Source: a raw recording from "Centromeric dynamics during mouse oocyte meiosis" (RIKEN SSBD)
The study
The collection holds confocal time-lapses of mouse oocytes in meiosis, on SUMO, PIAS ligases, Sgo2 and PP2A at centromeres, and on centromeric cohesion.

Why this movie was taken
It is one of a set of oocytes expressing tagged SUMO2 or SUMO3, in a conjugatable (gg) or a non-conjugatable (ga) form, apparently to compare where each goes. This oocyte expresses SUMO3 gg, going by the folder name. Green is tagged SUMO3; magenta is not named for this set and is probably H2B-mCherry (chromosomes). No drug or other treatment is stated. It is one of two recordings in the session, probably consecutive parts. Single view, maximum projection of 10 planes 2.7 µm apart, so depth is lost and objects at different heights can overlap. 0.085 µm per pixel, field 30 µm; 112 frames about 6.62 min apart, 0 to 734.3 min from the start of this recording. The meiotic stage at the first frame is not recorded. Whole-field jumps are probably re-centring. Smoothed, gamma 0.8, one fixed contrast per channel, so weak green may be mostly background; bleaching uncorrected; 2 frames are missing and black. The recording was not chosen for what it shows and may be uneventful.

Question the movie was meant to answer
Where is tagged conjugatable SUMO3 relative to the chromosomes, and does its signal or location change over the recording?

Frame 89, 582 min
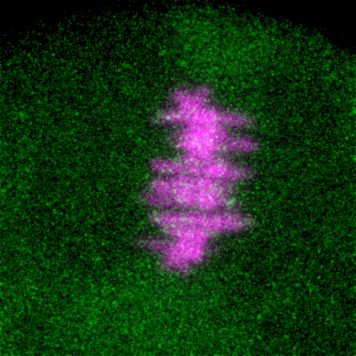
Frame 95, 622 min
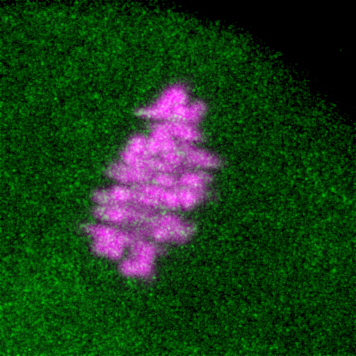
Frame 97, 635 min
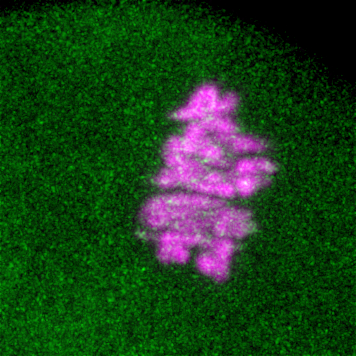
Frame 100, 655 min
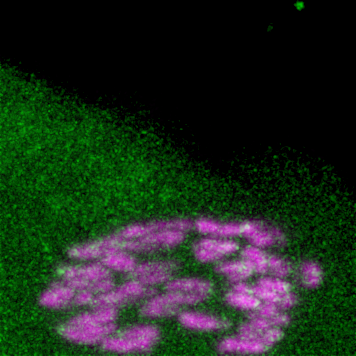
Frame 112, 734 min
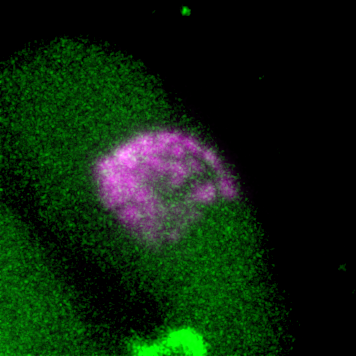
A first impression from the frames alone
A very bright SUMO3 structure grows at the division cleft and becomes the strongest SUMO3 signal in the oocyte. Seen: a thin streak at 688 min becomes a wide patch by 708 min (about 4 to 14 µm²) and a very bright mass at the field edge by 734 min, with little chromosome label. The brightness far exceeds any chromosomal SUMO3. Similar patches or rings in a second SUMO3 gg and a SUMO2 gg oocyte (from the summary) argue against debris. Inference: midbody or midbody cap, either sumoylated in place or trapping SUMO3 mRNA and translating it locally; mouse oocyte midbodies are reported to hold a cap facing the polar body. Local translation of an injected tag is an alternative to conjugation and would be informative in its own right.

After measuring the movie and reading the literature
SUMO collects where the polar body pinches off
In three of three mouse eggs carrying a fluorescent, attachable form of SUMO2 or SUMO3 and filmed through division, a bright disc- or cup-shaped SUMO patch with only faint chromosome-channel signal appeared between the egg and its first polar body, roughly half an hour after the chromosomes separated; whether attachment causes it was not tested.

The decisive tests are missing: no midbody marker, no non-conjugatable (ga) oocyte with its cleft in view at the right time, no unrelated fluorescent protein and no endogenous SUMO stain. One ga oocyte divides, but its cleft leaves the field by about +33 min, when the gg structure is only starting; the other does not divide. So what follows is a place and a time, not a cause.

As a mouse oocyte finishes meiosis I it pinches off a small polar body, and a midbody forms in the neck between the two cells. In this oocyte, expressing conjugatable SUMO3, the chromosomes part at about 655 min. Half an hour later a thin green streak appears on the egg-facing border of the polar body. Clear of the field edge, its projected area goes from 1.8 to 11 um2 in 20 min; it then reaches the edge and saturates. Its p95 ends at about six times cytoplasm, against two to three for chromosomes, and it outshines them only from about 46-53 min after anaphase.

It repeats. A second SUMO3 gg oocyte shows an edge streak by eye at +26 min, a ring or cup by +66 min, and later a plate against the polar-body DNA, last seen at +185 min. A SUMO2 gg oocyte shows an unsaturated patch brightest at about +80 min, which then fades. That is three of three gg oocytes followed through division, from one dated set.

Projection could not easily create the patch, but it can distort it. Stack entry, tilt and re-centring may add to the apparent growth, and the second oocyte's patch drops out of view and returns. Stripes in the SUMO2 oocyte fit coarse sections of a tilted cup. Ratios to cytoplasm are inflated by an unknown black level.

Midbody or its remnant is the best identity (about 80%), inferred. The nearest paper opened shows a mouse oocyte midbody with a cap toward the polar body, enriched RNA, ribosomes and nascent protein, and a remnant between egg and polar body. What remains new is tagged SUMO2/3 there. SUMO attached to or binding midbody proteins (about 40%) competes with trapped tag, locally translated or not. Red in the patch is 2-6 times its surroundings. Debris supports bleed-through in the main movie only, so the red channel does not decide.

The probable source paper was found only as a citation and could not be read. Other leads are SUMO-dependent abscission through KIF4A (abstract) and SUMO in the worm oocyte central spindle. The next test is gg, ga and plain EGFP centred on the cleft with MKLP1, plus endogenous SUMO2/3.

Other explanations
1. Local translation of injected tag mRNA in the midbody, with trapped product (about 30%). For: PMC10654508 reports poly-A RNA, ribosomes and nascent protein there, on the egg side and stopped by the cap. Also for, or at least not against: the red channel in the patch is 2-6x its surroundings (main 4.1 vs 1.3, L13 5 vs 1, L18 about 28 vs 5), so some trapping of H2B-mCherry is not excluded. Bleed-through explains this in the main movie, where debris has a similar red/green ratio (about 0.02), but there was no such debris check in L13 or L18. The L18 ratio stays at about 0.3 as green grows, as bleed-through would, but co-trapping would give that too.
2. Passive retention, aggregation or tag overexpression (about 20%). For: cytoplasmic green rises through the movies and no unrelated fluorescent protein was examined. Against: the enrichment is large, but the 7-12x in L18 is uncertain because of the unknown black level.
3. Extracellular debris or autofluorescence (<4%). Debris exists in the main movie but as round, immediately saturated, mobile dots; the patch stays at the junction and recurs in 3 of 3.
4. Chromatin fragment or polar-body nucleus (<3%). Magenta is far below chromosomes.
5. Display, projection or re-centring artefact: very unlikely (<3%) to create the patch itself, but quite likely to contribute to its apparent growth, size, stripes and coming and going.
6. Another SUMO-rich organelle at the neck, for example a nucleoporin or lamella stack (about 5%). Stripes in L18 suggest layers, but 2.7 um sections of a tilted cup in a maximum projection would give the same.

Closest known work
Nearest paper opened: PMC10654508 (passages). Same: a mouse oocyte meiosis I midbody, a remnant lasting between egg and polar body, a cap toward the polar body, and enriched RNA, ribosomes and nascent protein. Differs: MKLP1 and HPG labelling; no SUMO text appeared in the passages returned. Left as new: only that tagged gg SUMO2/3 concentrates at this place (3 of 3 oocytes), with its timing.
PMC13689505 (opened). A review of the same architecture; the passages returned concern the cap and translation and none mention SUMO.
PMC7390632 (abstract only). SUMOylated KIF4A adjacent to the midbody regulates abscission. Same: SUMO acting at cytokinesis. Differs: one substrate, no bulk SUMO2/3 structure described in the abstract.
PMC6679583 (opened). SUMO controls protein localisation in the anaphase I central spindle of C. elegans oocytes. Differs: worm, early anaphase, not a lasting post-division structure.
PMC9194678 (opened). SUMO and PML clients in mouse oocytes; the search found no midbody or telophase passage.
PMC4652202 (abstract only). GFP-Cep55 from injected mRNA concentrates at the mouse oocyte midbody, so a tagged protein can do this; Cep55 is a resident midbody protein.

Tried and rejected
Debris was examined and rejected: shape, fixed place and recurrence separate the patch from the round dots.
The ga movies looked like a negative control, but the cleft is out of view at the relevant times in L10 and L3 shows no division, so no gg/ga difference is claimed.
A whole-movie blob detector at 2x cytoplasm gave many background hits in gg and ga alike (63 frames in main, 43 in L13, 47 and 45 in the two ga movies) and is not evidence of specificity; only visually confirmed cleft objects were kept. The second detector missed the L13 streak at +26 min and picked unrelated haze at frames 82 and 84, as well as some in early L18 (frames 70-71).
Chromosome ratios in L18 from frame 81, some chromatin distances of 0.1 um in L18, and early hits were discarded, because faint red in the bright patch crosses the mask threshold.
My first reading, that lack of red enrichment argues against trapped translation, was dropped: red is 2-6x the surroundings in the patch, and bleed-through is supported only in the main movie.
The 12x and 27x cytoplasm figures for L18 are not relied on, since the black level is unknown.
L18 stripes are not read as real lamellae because of coarse z projection.

